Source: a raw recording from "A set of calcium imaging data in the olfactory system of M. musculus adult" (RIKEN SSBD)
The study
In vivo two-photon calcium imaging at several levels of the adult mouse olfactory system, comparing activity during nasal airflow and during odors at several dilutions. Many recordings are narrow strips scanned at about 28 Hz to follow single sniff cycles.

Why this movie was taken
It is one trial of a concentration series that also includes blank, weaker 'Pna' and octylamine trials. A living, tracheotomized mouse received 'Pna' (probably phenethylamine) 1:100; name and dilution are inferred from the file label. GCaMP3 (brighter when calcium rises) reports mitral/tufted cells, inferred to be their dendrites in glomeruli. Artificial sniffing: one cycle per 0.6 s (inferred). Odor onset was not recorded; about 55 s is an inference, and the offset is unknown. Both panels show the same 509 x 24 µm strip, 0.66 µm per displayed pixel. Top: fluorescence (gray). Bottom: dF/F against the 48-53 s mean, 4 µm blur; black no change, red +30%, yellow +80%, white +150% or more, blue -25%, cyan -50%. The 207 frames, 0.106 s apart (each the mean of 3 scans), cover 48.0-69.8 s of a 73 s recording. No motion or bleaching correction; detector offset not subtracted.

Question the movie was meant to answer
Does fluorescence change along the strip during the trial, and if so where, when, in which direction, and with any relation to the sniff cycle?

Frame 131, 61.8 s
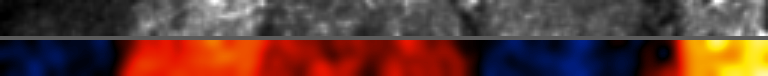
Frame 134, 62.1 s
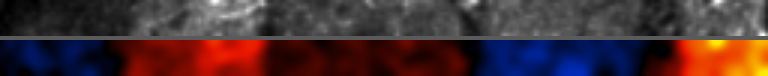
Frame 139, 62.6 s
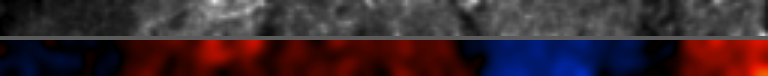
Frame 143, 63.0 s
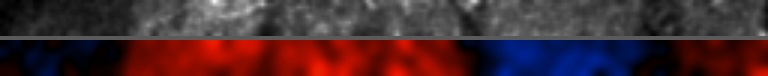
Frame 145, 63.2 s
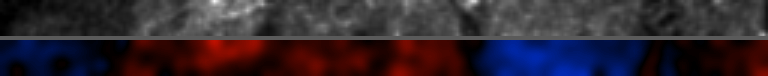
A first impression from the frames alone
Middle mitral/tufted dendrites are mildly suppressed during odor, then excited above rest on several successive sniffs as the odor response fades. Seen: the middle sits about 3-4% below rest with a blunted sniff rhythm during the odor. It then rises to about 18-20% at 61.8, 62.3-62.4, 62.9-63.0 and 64.2 s and subsides to about 10% by 66 s. The rise begins at 61.0-61.8 s, while the far end is still near 75% and the dim end is still suppressed. It is therefore not simply the mirror of the neighbors' recovery. Its borders are sharp and it repeats with the sniff, which argues against drift. Inference: airflow drive is amplified after release from inhibition, intrinsic rebound occurs in tufted cells, or a low-sensitivity receptor channel is recruited late. A sniff-gated offset response would let glomeruli signal that an odor has ended.

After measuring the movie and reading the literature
A smell-detecting patch brightens after odor ends
In three of three trials with one odor, a patch of a mouse's olfactory bulb that hardly responded to the odor brightened for about five sniffs as the odor faded, most after the strongest dose, but a smaller rise also appeared in the one trial with no odor.

Tests that could settle this are missing: repeats per dose, varied odor duration, flow and valve traces, and sensory-axon imaging. The one available control, a single blank, is partly unfavorable.

What is seen. The middle of the strip, about 116 um of dendritic neuropil and probably one or two glomeruli (inferred), brightens slightly with each artificial sniff. During the strongest Pna it sits about 3% below rest and its sniff rhythm shrinks from 6.9 to 4.1%. As the far glomerulus starts to lose its response, near 61.1 s, the middle rises with the next sniffs, reaches 19-21% from 61.8 to 62.9 s and fades after 64.2 s. Raw gray values show it too. Gaps do not share it, and neither position nor texture contrast changes enough to explain it. The observation is real.

How far it repeats. It occurs in 3 of 3 Pna trials at the same sniff, with four-cycle means of 13.2, 8.7 and 5.7% for 1:100, 1:300 and 1:900. The change is specific to place: sniff gain rises in the middle but falls below half in the broad glomerulus. That speaks against a simple flow increase in these trials. However, the blank also rises, by 4.3%, from about 62.0 s, with a gain of 1.42 against 1.46 after 1:900; its first patch and far end rise too. In raw display units the brighter blank falls between the two weaker doses. The excess over blank is thus secure only at 1:100 and likely at 1:300. Octylamine does not show it clearly: the region was already up 4.7% during odor and barely followed sniffs. Dose and file order coincide. The late 5-6% residue is shared by other regions and may be drift.

What is untested. At the weaker doses the rise comes without clear suppression (-0.4 and +1.3% during odor), so rebound from inhibition is not required. A temporary, local increase in the airflow response after odor removal is the most economical reading, but a valve-related flow change probably contributes, and sensory and bulbar causes cannot be separated.

What is known. PMC13066794 reports mitral/tufted glomeruli suppressed during odor and excited afterward, opposite to the ON pattern. PMC8474650 and PMC3578271 report uncommon glomerular OFF responses, the latter proved by varying duration. What may be new is the three-dose ordering and its appearance in single controlled sniffs, from one trial per dose in one mouse. The dataset's own paper could not be read.

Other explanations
1. Valve or airflow change at switch-off raising mechanosensory drive. For: blank rises near the same time in the middle (4.3%), first patch (8.9%) and far end (5.5%), with sniff gains 1.42, 1.27 and 1.78. Against as full cause: about 0.7 s later in the blank; larger after 1:100; in odor trials the broad region's sniff gain falls. About 0.17 as full cause; likely contributor.
2. Spontaneous fluctuation. For: blank also shows a one-cycle bump at 58.5 s (2.9%, peak-to-trough 12.6%) and slow changes elsewhere. May explain the blank event. Against: same sniff in 3 of 3 Pna trials. About 0.05 for those.
3. Late-recruited receptor channel or residual odor. For: the broad region under octylamine rises from about 60 s and stays high. Against: the middle rises just as odor responses decline, with steady sniff phase. About 0.08.
4. Motion, focus, scatter or bleaching. Against: shift at most 0.25 px in the three Pna trials and blank, contrast changed by 5% or less, correlation with baseline texture 0.97-0.98 after Pna, gaps do not rise. Pure axial motion is made unlikely but not excluded. About 0.05.
5. Trial order or gain, affecting the dose ordering rather than the event. Dose order and file order (7, 8, 9) coincide. The blank is about 50% brighter; in linearized display units its rise (6.1) lies between 1:900 (4.8) and 1:300 (6.9), against 11.4 at 1:100. Ranking against the blank therefore depends on baseline normalization.

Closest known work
Nearest: PMC13066794 (opened, passages read). Two-photon GCaMP6f of mitral/tufted glomerular dendrites in awake mice; ON and OFF responses are anticorrelated, with rebound excitation of glomeruli after suppression during odor. Same: cell type, compartment, direction; the broad glomerulus here (excited, then below rest) is the opposite partner. Differs: awake, many glomeruli; says scaling across concentration remains to be tested. Left as new: three-dose ordering and sniff-by-sniff amplitude, one trial each.
PMC8474650 (opened, passages read): output glomeruli with on-and-off (28/500), off (2/500) and suppressed (9/500) responses; complex dynamics not seen in input.
PMC3578271 (opened, passages read): OFF responses in 3% of responding juxtaglomerular cells and 2% of glomerular regions; varied odor duration, the control missing here.
PMC8127944 (opened, passages read): cites rebound in tufted cells; extends analysis 1 s past plume end.
PMC3610170 (opened, passages read): sniff bursts at offset can give apparent responses; steady sniff frequency and phase here argue against changed rate.
PMC8059884 (opened, passages read): mitral/tufted suppression nearly always matched by reduced glutamate, so lateral inhibition should not be assumed.
PMC11908152, PMC4219419 (opened, passages read): concentration-dependent suppression; fast on/off kinetics of tufted cells. No matching result in the passages read.
PMC3027679, PMC3398873 (not opened): airflow rate shapes bulbar odor responses.

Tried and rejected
- Motion and focus: whole-pixel and subpixel registration plus texture contrast found nothing of the needed size. This measure was not validated against a known focus change. Registration of the far end failed because its brightness changed too much and was not used.
- Sniff frequency or phase change at offset: none, about 1.67 Hz.
- Uniform airflow gain after odor: rejected for the Pna trials, since broad-region gain falls to 0.35-0.45. Not rejected for the blank.
- Bleed-through: gaps do not rise with the middle.
- Processing: the dF/F window (48-53 s) is stable, and raw gray values show the same rise. Averaging 3 scans gives 5.7 frames per sniff, so single peaks vary, but cycle fits use all frames. The 48-69.8 s excerpt hides earlier behavior, so longer drift cannot be judged.
- Octylamine as replicate: weak test, since this region's sniff rhythm was only 1.7%.

